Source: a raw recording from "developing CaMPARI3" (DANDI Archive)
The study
CaMPARI is a fluorescent calcium sensor that violet light converts permanently from green to red while calcium is high. Its fluorescence also dims reversibly on binding calcium, so its sign is opposite to GCaMP. To develop CaMPARI3, CaMPARI1 and candidate variants were expressed in mice with viral vectors and compared by two-photon imaging of living visual cortex.

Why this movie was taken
It samples CaMPARI1 variant 9 (retro-orbital PHP.N-capsid virus) in living mouse phpV9-3, visual cortex, 80 µm deep by the recording's name, excited at 950 nm, during visual stimulation (type and timing not stored). Left: fluorescence; active neurons should darken. Right: same area, dimming below each pixel's 85th percentile in the clip, in noise units, shown white. 150 frames, 0-59.6 s, about 0.4 s apart, each averaging 12 raw frames; the first 1800 of 9640 raw frames. Cropped to 172x172 of 512x512 px, placed using the authors' traces, so not random; smoothed in time and space, fixed contrast. Scale not recorded. Motion and bleaching are uncorrected; faint flickering mottle is noise, and tissue movement, bleaching, stray light or vessel shadows can also show.

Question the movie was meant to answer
Does this variant's fluorescence change over time in visual cortex during visual stimulation, and if so where, when, and locally or across the field?

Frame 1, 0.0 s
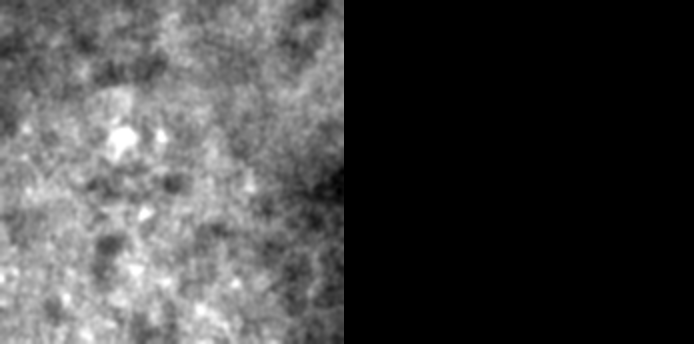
At 80 µm, this patch of visual cortex is probably layer 1 or its border with layer 2: mostly neuropil, the mesh of dendrites and axons where inputs meet, with few cell bodies. The virus has made neurons produce CaMPARI1 variant 9. When a neuron fires, voltage-gated channels admit calcium, and NMDA receptors can add more at active synapses; calcium binds the sensor's calmodulin, which grips its partner peptide and dims the green chromophore. Pumps and exchangers then clear the calcium and fluorescence recovers, usually over seconds with CaMPARI. Visual stimulation should therefore darken responsive cells and processes, and shared input could darken neuropil broadly.

The sensor fills a diffuse, grainy neuropil, with one compact, very bright body, probably a strongly expressing soma or thick process, and a fainter rounded profile beside it. Small bright spots may be dendrites cut in cross-section. Dark rounded gaps are probably unlabelled cells or nuclei, and the broader dark zone at one margin could be a vessel's shadow.

No part of the tissue registers as dimmed, so the sensor is near its brightest for this clip. That fits low calcium, but unbleached sensor would also look brightest at the start, and brightness across cells mainly reflects expression, so resting calcium cannot be read from this frame.

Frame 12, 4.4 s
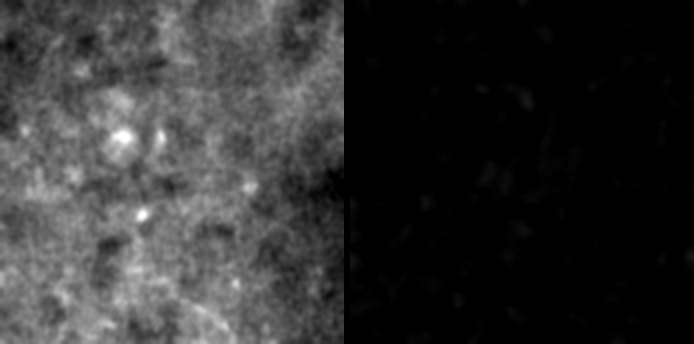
The sensor is losing fluorescence across the whole patch, in steps: a small early fall, a pause near 0.8–1.6 s, a fast drop between 2.0 and 2.8 s, and a further drop from about 3.6 s. By 4.4 s the field is about 14% dimmer than at the start, and the very bright body fades too, its lower part falling below its top so that it looks rounded, more like a soma. Bleaching, or the dark state that green proteins related to Eos, CaMPARI's parent, can enter under illumination, would give a loss that is fastest at the start and then slows. The later, faster steps suggest something is added to it, such as calcium entering dendrites and axons through shared input, or tissue settling.

Some small bright profiles fade while a curved, thin process, probably a dendrite or axon, becomes clearer, so a slight focal shift probably contributes, perhaps also to the soma's new outline. The dimming map shows only faint scattered specks because most tissue is still above its 85th-percentile reference. No cell stands out as a separate calcium response; recovery later would favour calcium, continued decline bleaching.

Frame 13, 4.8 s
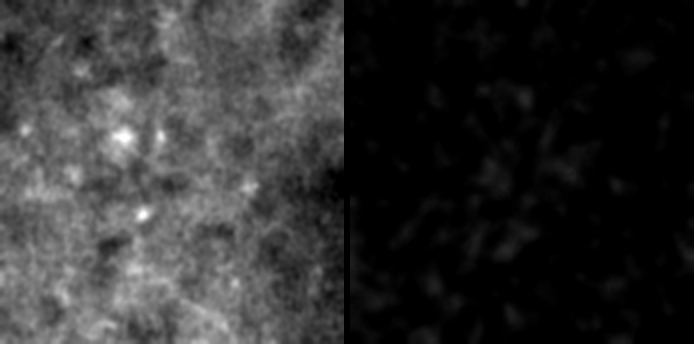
The neuropil keeps losing fluorescence, and several patches of it now fall just below their 85th-percentile reference. In the dimming map these faint, irregular patches are more numerous and slightly stronger than 0.4 s ago. They lie mostly in the mesh between the bright profiles, while the bright soma-like body and the small bright spots do not register as dimmed.

Calcium entering a cluster of dendrites and axons through shared input could darken neuropil this way, and CaMPARI responses do build over fractions of a second to seconds. But the signal is barely above the mottle, the patches have no cell-like outline, and a slow, field-wide decline would push pixels past their reference piecemeal in just this way. Smoothing in time also makes neighbouring frames resemble each other, so persistence over one step is weak evidence. Bleaching or slight tissue movement therefore remains at least as likely as activity. If these patches deepen together and then recover, calcium becomes the better explanation.

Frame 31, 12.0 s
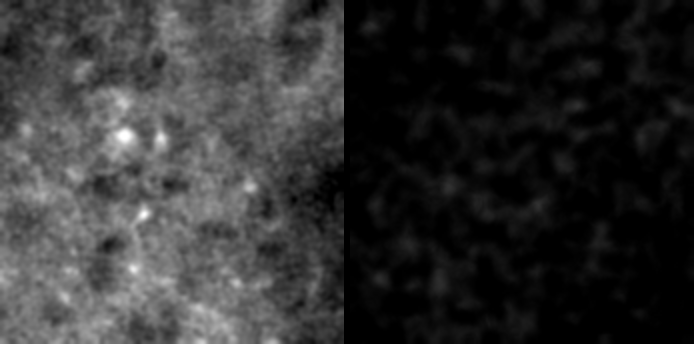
The neuropil recovered and then dimmed again, so its fluorescence is moving reversibly. The patches at 4.8 s were gone by 6.0 s, and apart from faint specks at 8.4 s the tissue stayed near or above its reference until 10.8 s. Bleaching therefore cannot explain those patches, as I suggested earlier, though it may still underlie the initial fall.

By 12.0 s weak dimming covers almost the whole neuropil, having appeared within about 1.2 s. Calcium entering many dendrites and axons together, through shared visual input or a change in arousal, could do this. But the tissue probably also shifted in depth: a thin process below the small bright profile has become clearer, the curved process farther away has faded, and unlabelled gaps look darker. Such a shift can dim neuropil without any calcium change. The bright soma-like body does not stand out as dimmed, so no cell-specific response is evident. Repeated dimming with structures unchanged would favour calcium.

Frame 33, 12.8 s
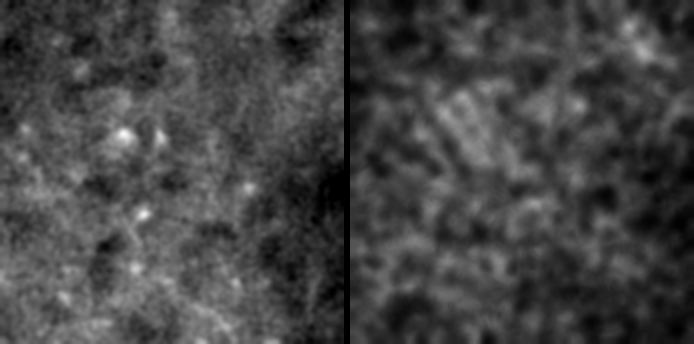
The neuropil is now dimming much more strongly and together: the weak signal at 12.0 s rises at 12.4 s and again at 12.8 s across nearly the whole patch, while most bright profiles keep their positions. Calcium entering many dendrites and axons at once, through visual input or arousal, would darken the mesh this way, and a build-up over about a second suits CaMPARI.

An elongated zone spanning the bright soma-like body and the fainter profile beside it now dims more than its surroundings, so the body is no longer exempt, as it seemed earlier. Its neuron may be active, but the zone crosses both profiles and does not match a cell outline.

Another strong patch lies near a poorly labelled gap, and a thin process has sharpened while the process below the small bright profile has weakened, so a depth shift probably contributes. Less light reaching or leaving the tissue could also dim everything. Recovery with the same structures in focus would favour calcium.

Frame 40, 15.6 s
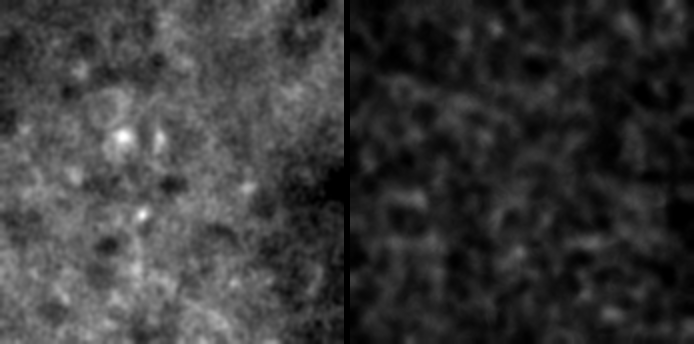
One cell, the ring-shaped soma beside the bright body, probably carried a calcium rise stronger than the neuropil's. Between 12.8 and 13.6 s the elongated zone, which I said matched no cell outline, resolves into two rounded areas: a ring with a weaker centre, and a disc over the bright soma-like body. The ring suggests sensor in the cytoplasm around a poorly labelled nucleus, and a ring-shaped profile is visible there by 15.6 s. Relative to the surrounding mesh this soma falls by up to 15%, deepest at about 13.6–14.0 s, and most of that extra dimming is gone by 15.6 s, which suits calcium being cleared and released from the sensor over one to two seconds.

The disc is weaker evidence. The bright body darkens by nearly the same fraction as the mesh, and a brighter structure scores higher in noise units, so its neuron need not have fired.

The neuropil itself recovers slowly: it passes its minimum near 13.2 s, regains only about a fifth by 14.4 s, pauses, and is still well below its earlier level at 15.6 s. The process below the small bright profile blurs and a gap becomes rounder, so a depth shift could still contribute to the soma's dimming.

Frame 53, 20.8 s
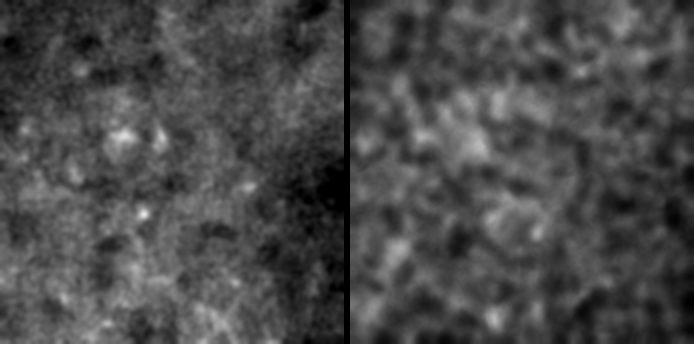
The neuropil rested for about 4 s, rising to its brightest near 19.6 s, then dimmed across the whole patch within about 1.2 s, by roughly 9%. Almost nothing registers below reference at 19.2 s and only faint mottle at 20.0 s, so this drop is abrupt and does not continue a steady bleach. Calcium entering many dendrites and axons together could produce it. It follows the 12.0–12.8 s episode by about 8 s, as that followed the weak patches at 4.8 s. Published CaMPARI recordings of visual cortex showed a moving grating for 4 s followed by 4 or 8 s of gray (PMC9871923), so an 8 s visual cycle is plausible, though the timing here is not stored.

The bright soma-like body loses fluorescence again, but by nearly the same fraction as the neuropil; its stronger score partly reflects its brightness, so it gives no clear cell-specific response. A second rounded patch dims in neuropil between unlabelled gaps.

The ring-shaped profile fades and a rounded gap flattens, a change begun by 19.2 s, so depth shift recurs too. The poorly labelled margin also darkens, but less than the well-labelled mesh, as expected if fluorescence everywhere falls by a similar fraction; this does not separate sensor dimming from light loss.

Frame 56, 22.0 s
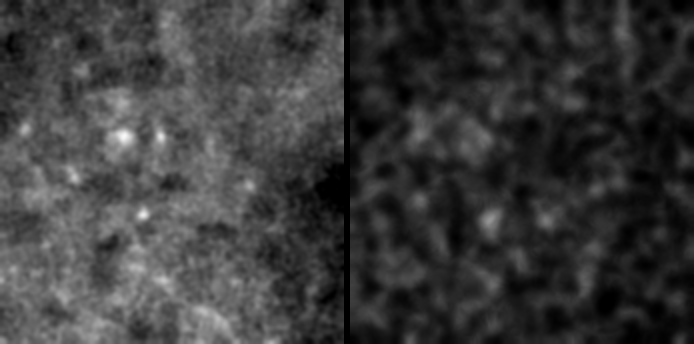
The neuropil begins to recover across the patch but is only about a third of the way back by 22.0 s. Its minimum is at 20.8–21.2 s, so the fall took about 1.2 s and the return is slower, as expected if calcium enters many dendrites and axons together and is then cleared and released from the sensor.

The dimming over the bright soma-like body strengthens to 21.2 s as the surrounding mesh levels off and leaves a weak disc at 22.0 s, with a neighbouring area also slow to recover. A soma holding calcium longer than fine processes could do this, but the body's loss, as a fraction of its own brightness, is only a few percent beyond the mesh's, within the range of other patches. It is therefore no firm sign that this neuron fired.

The second rounded patch, which I placed in neuropil, breaks up into two compact spots that outlast it, one at the small bright profile and one beside the flattened gap. They could be active processes, but spots at such edges are also what a slight displacement produces. The flattened gap has not rounded again, so the neuropil brightens without a full return of focus, which weakens depth shift as its sole cause.

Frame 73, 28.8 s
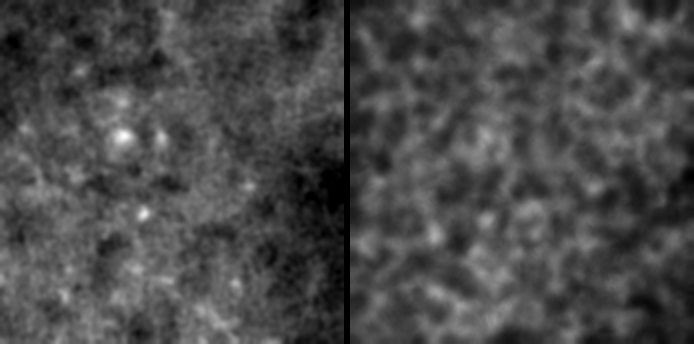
The neuropil dims together again at 28.8 s, about 8 s after the last episode, so field-wide dimming now recurs near 12.8, 20.8 and 28.8 s, with weaker patches at 4.8 s. This regularity strengthens the case for visual drive raising calcium in many dendrites and axons at once, although the stimulus timing is unknown. The fall is abrupt: little lies below reference at 27.6 s, so bleaching cannot explain it.

A weaker, brief dimming at 24.0–24.4 s is gone by 25.6 s. It falls about 3 s after the previous trough, between the main episodes. If each stimulus lasts about 4 s, as in published CaMPARI recordings (PMC9871923), this could be a response to its end, but that is a guess.

At 28.8 s the soma-like body barely exceeds its surroundings, so its neuron shows no separate response yet, and the ring-shaped soma does not repeat the strong extra dimming it showed after 12.8 s. The ring-shaped profile and curved process also fade between 27.6 and 28.8 s, so a depth shift accompanies this dimming too, and rhythmic movement or light loss could also produce it.

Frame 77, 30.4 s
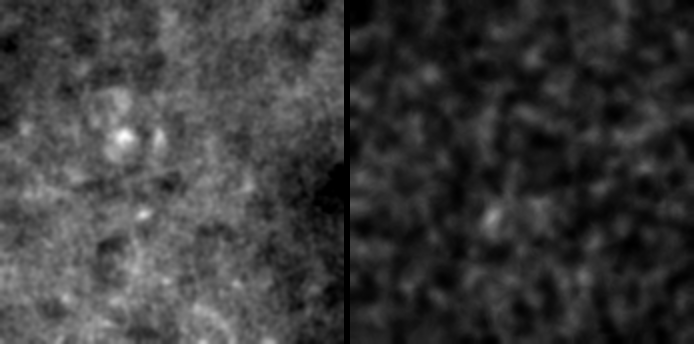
The neuropil starts to recover across the patch after 29.2 s and is about halfway back by 30.4 s, so this third large dip again fell within about 1.2 s and is reversing more slowly, as expected if shared input raised calcium in many processes and it then cleared. The bright soma-like body does not lag: its weak disc fades with the surrounding mesh and is nearly gone by 30.4 s, so its neuron probably responded little.

The slow exception is the small bright profile, which dims further to about 29.6–30.0 s and stays low at 30.4 s, with a faint thin line leading from it toward the soma-like body. A dendrite or axon holding calcium could look like this. However, the profile also changes shape while the ring-shaped profile reappears, a curved rim emerges in another part of the neuropil and the flattened gap rounds. The focal plane is therefore probably shifting, which explains this spot at least as well and makes movement a stronger rival for the whole dip.

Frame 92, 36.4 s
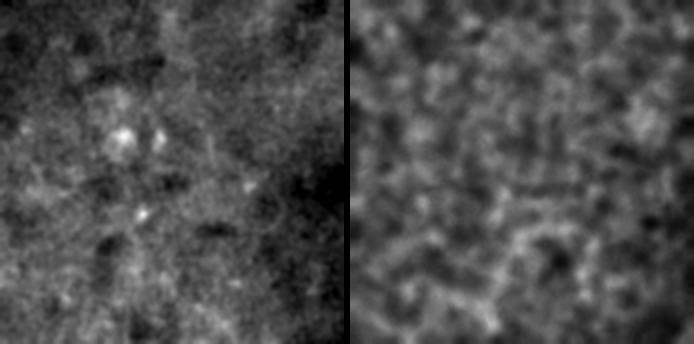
The neuropil is dimming together again, having rested near its brightest at 33.6–34.4 s, begun to fall weakly at 35.2 s and dropped across nearly the whole patch by 36.4 s. This comes about 8 s after the 28.8 s episode, so the rhythm now holds for a fourth large dip. Repeated visual drive raising calcium in many dendrites and axons would fit, though stimulus timing is unknown. A faint field-wide dip at 32.4 s, gone by 33.6 s, falls 8 s after the one at 24.4 s, so the weak dip I set outside the rhythm may belong to it.

The bright soma-like body does not stand out, so its neuron shows no separate response yet. The strongest dimming forms curved bands, partly along the edges of unlabelled gaps, which have flattened and darkened, while the curved rim in the neuropil fades. That pattern suggests tissue shifting in depth, so rhythmic movement remains a serious rival to calcium.

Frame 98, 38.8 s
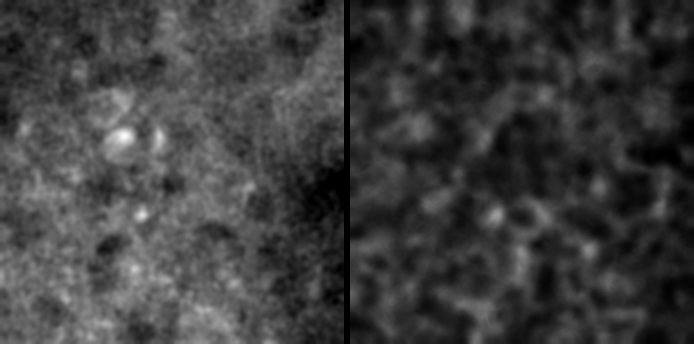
The neuropil completes its fourth large dip, darkening further to about 36.8–37.2 s and then brightening across nearly the whole patch, though it is only about halfway back by 38.8 s. The fall from 36.0 s took under a second, while this partial return has taken about 2 s, much like the earlier dips, and suits calcium being cleared from many dendrites and axons and slowly leaving the sensor. The bright soma-like body dims by no more than the surrounding mesh and recovers with it, so its neuron again shows no separate response.

The small bright profile is the exception: its spot stays dim at 38.8 s with a small ring of dimming beside it, much as after the 20.8 and 28.8 s dips. A process holding calcium could repeat this way. However, the ring-shaped profile reappears and the flattened gap fades or rounds, so the focal plane shifts here too, and I favour displacement for this spot. The neuropil begins recovering by 37.6 s, while the gap is still flattened, so focus alone may not explain the whole dip; transient light loss could contribute.

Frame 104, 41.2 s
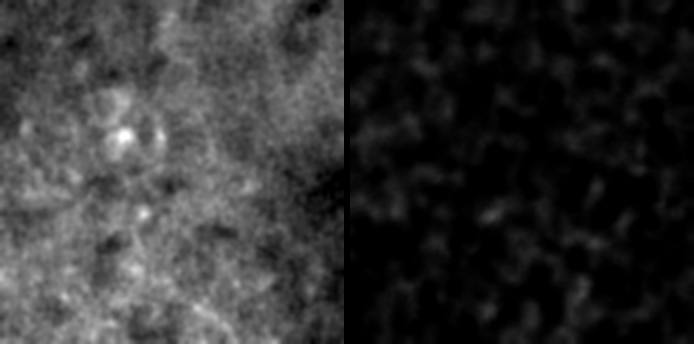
The neuropil finishes recovering and by 41.2 s is back near its brightest, so the fourth large dip was fully reversible. Recovery pauses on the way: a faint, even dimming returns at 40.0–40.4 s, including a weak disc over the bright soma-like body, then clears. It barely exceeds the mottle, but it falls about 8 s after the weak dips at 24.4 and 32.4 s, so each cycle may contain a large dip and a smaller one. Two phases of a repeating stimulus could drive calcium this way, though periodic light loss or movement could too.

The spot and ring at the small bright profile fade by 40.0 s and give way to a streak as the profile itself dims, while a curved process sharpens in the neuropil and the ring-shaped profile blurs. These point to another depth shift rather than a calcium-holding process. Yet the neuropil brightens through this shift, with the gap still flattened, so focus alone does not set its brightness.

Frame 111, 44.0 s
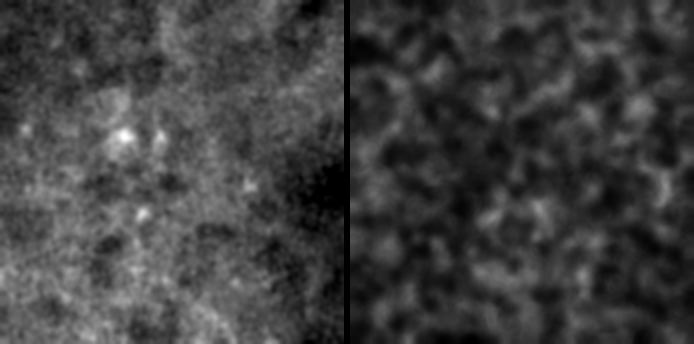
The neuropil is starting a fifth large dip, about 8 s after the fourth, so the rhythm persists. It rests near its brightest from 41.6 to 42.4 s, then weak dimming appears by 43.2 s and strengthens across nearly the whole patch by 44.0 s. This graded onset resembles the one at 35.2–36.4 s and would suit calcium building up in many dendrites and axons under repeated visual drive, although stimulus timing is unknown.

The bright soma-like body stays bright and dims less than the mesh around it, so its neuron shows no response yet. The small bright profile dims earlier, already faintly below reference at 42.0–42.4 s and strongest around 43.2–43.6 s, before the field-wide signal strengthens. Calcium entering that process first is possible, but the curved process and nearby gaps blur while another small profile sharpens, so a depth shift is likelier. The poorly labelled margin also darkens, keeping light loss open for the broad dimming.

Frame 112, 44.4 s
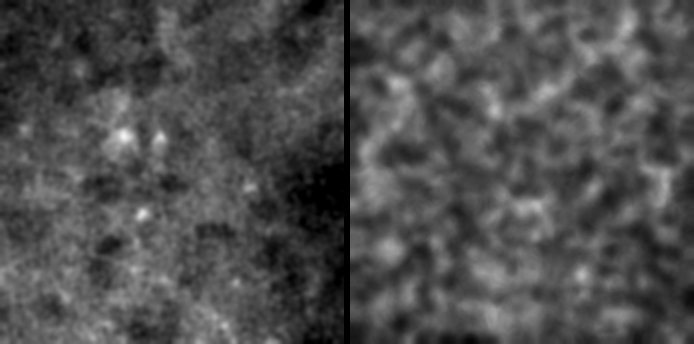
The neuropil's fifth large dip deepens quickly: the dimming that was weak and patchy at 44.0 s now covers nearly the whole patch, including mesh that was close to its reference one step earlier. A faster fall after a slow start, about 8 s after the fourth dip, suits calcium entering many dendrites and axons together under repeated drive, probably visual.

The bright soma-like body, which lagged the mesh at 44.0 s, now dims too, but only to about the level around it. Its neuron therefore still shows no separate response; a dimming that clearly exceeds the neuropil's, as the ring-shaped soma showed at 13–15 s, would be needed.

The small bright profile sharpens and its own dimming weakens, while a stronger band appears beside it, along the edge of an unlabelled gap. Other gaps flatten or gain crisper edges. Opposite changes in neighbouring structures indicate displacement, so depth shift accompanies this dip as well, and light loss could still contribute to the field-wide part.

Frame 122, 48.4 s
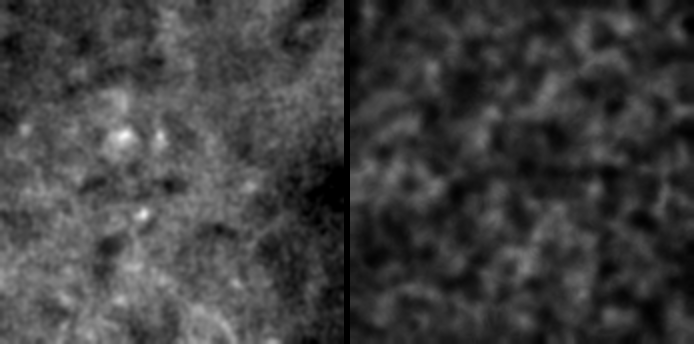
The neuropil recovers slowly and incompletely after its fifth dip. It is darkest near 44.8 s, brightens a little to 46.8 s, dims slightly again at 47.6 s and is less than halfway back by 48.4 s. The small second fall comes about 3 s after the trough, like the weak dips at 24.0 and 32.4 s, so it may be the smaller dip of this cycle. Sustained or repeated calcium entry into many dendrites and axons would hold the mesh down this way, but so would slow light loss.

A rounded disc of dimming emerges over the bright soma-like body by 45.2 s, remains slightly above its surroundings through 47.6 s and is nearly gone by 48.4 s. It passes the test I set at 44.4 s only weakly: as a fraction of its own brightness the body falls just a few percent further than the mesh, no more than some patches without a cell. Its neuron may have held calcium longer, but this dip does not show it.

The small bright profile also stays dim until 47.6 s, but it elongates and tilts, the profile beside the soma narrows, and a curved rim emerges elsewhere in the neuropil. Depth shift therefore explains that spot better and could still contribute to the disc.

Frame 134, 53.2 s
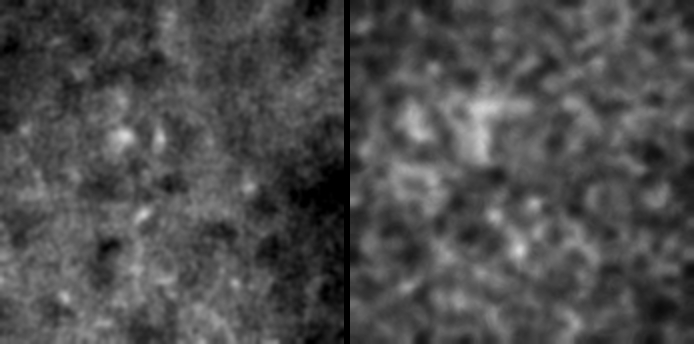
The neuropil enters a sixth large dip, about 8 s after the fifth, so the rhythm holds. Its fluorescence is near its brightest at 50.0–50.8 s, weak dimming spreads by 51.6 s, and it strengthens across nearly the whole patch by 53.2 s. Such a graded onset suits calcium accumulating in many dendrites and axons under repeated drive, probably visual.

The bright soma-like body joins earlier than in the fifth dip: a weak rounded patch lies over it at 52.4 s. By 53.2 s, however, this becomes an angular zone along one side of the body, reaching toward the fading ring-shaped profile, so displacement may explain it as well as somatic calcium. A disc outlasting the neuropil would favour activity.

The small bright profile again dims first, by about 51.6 s, but it elongates and tilts as the curved rim blurs, repeating the earlier depth shift. The poorly labelled margin darkens too, so light loss remains possible.

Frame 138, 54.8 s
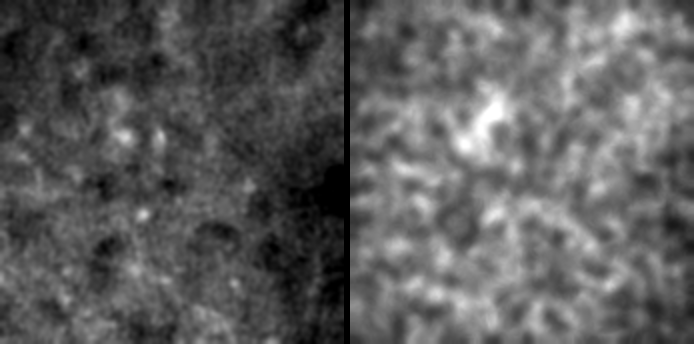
The neuropil deepens its sixth large dip in a second step. It had fallen since about 50.8 s to a first low near 52.8–53.2 s, about 8 s after the fifth trough, so the rhythm holds. It then only pauses at 53.6–54.0 s, regaining about a tenth of what it had lost, before falling further across nearly the whole patch by 54.8 s, to the lowest level so far. A second burst of calcium entry into many dendrites and axons would deepen it this way, from the same stimulus or a change in arousal, but movement or light loss could be added too.

The bright soma-like body loses fluorescence and shrinks. Dimming there strengthens with the mesh, but as an oblique band running from its lower side toward the ring-shaped profile, not a disc. Its neuron may be active, but the shape favours displacement for at least part of this.

The small bright profile rounds up, and an unlabelled gap sharpens into a crescent, so depth shifts again. The margin darkens too, but it would do so under either light loss or a loss of sensor fluorescence above and below the focal plane.

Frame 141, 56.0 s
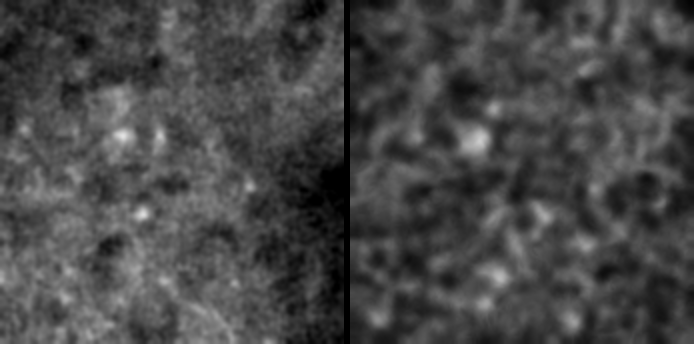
The neuropil passes its minimum at 55.2 s and brightens across the patch, while the cell at the bright soma-like body lags, probably because its calcium rise is stronger and lasts longer. The mesh has regained about a third of its loss by 56.0 s. Calcium clearing from many dendrites and axons and leaving the sensor could do this, but returning light would look similar.

Over the body, the oblique band gains a filled, rounded lower end by 55.2 s. By 55.6 s this is a compact disc with only a small separate spot left from the upper arm, and the disc still exceeds the fading mesh at 56.0 s. The body is now about 9% dimmer relative to the mesh than before the dip, the clearest separate response it has shown; its discs after the 20.8 and 44.4 s dips were too weak to tell from ordinary variation. The band I attributed partly to displacement therefore probably combined a somatic response with a shifting edge.

Depth also shifts: the crescent-shaped gap softens, the profile above the body broadens and a curved rim reappears. Displacement could still contribute to the disc.

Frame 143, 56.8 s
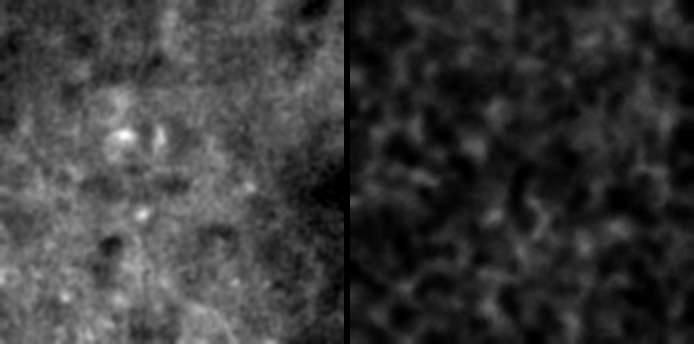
The neuropil and the cell at the bright soma-like body are both recovering: about 1.6 s after the 55.2 s trough the mesh has regained roughly four fifths of what it lost since 50.4 s and is still brightening. That suits calcium being cleared and released from the sensor, though it does not exclude returning light.

The disc over the body weakens but still exceeds its surroundings at 56.4 s, and by 56.8 s only a faint patch remains. The soma's extra dimming therefore fades within about a second, and its lower part refills as the disc fades, as expected if cytoplasmic sensor is recovering.

However, the body also widens into a cap-like shape, the small bright profile dims and tilts while keeping a weak dimming spot, and an unlabelled gap becomes smaller and rounder. Depth is still shifting, so refocusing could account for part of the soma's apparent recovery.

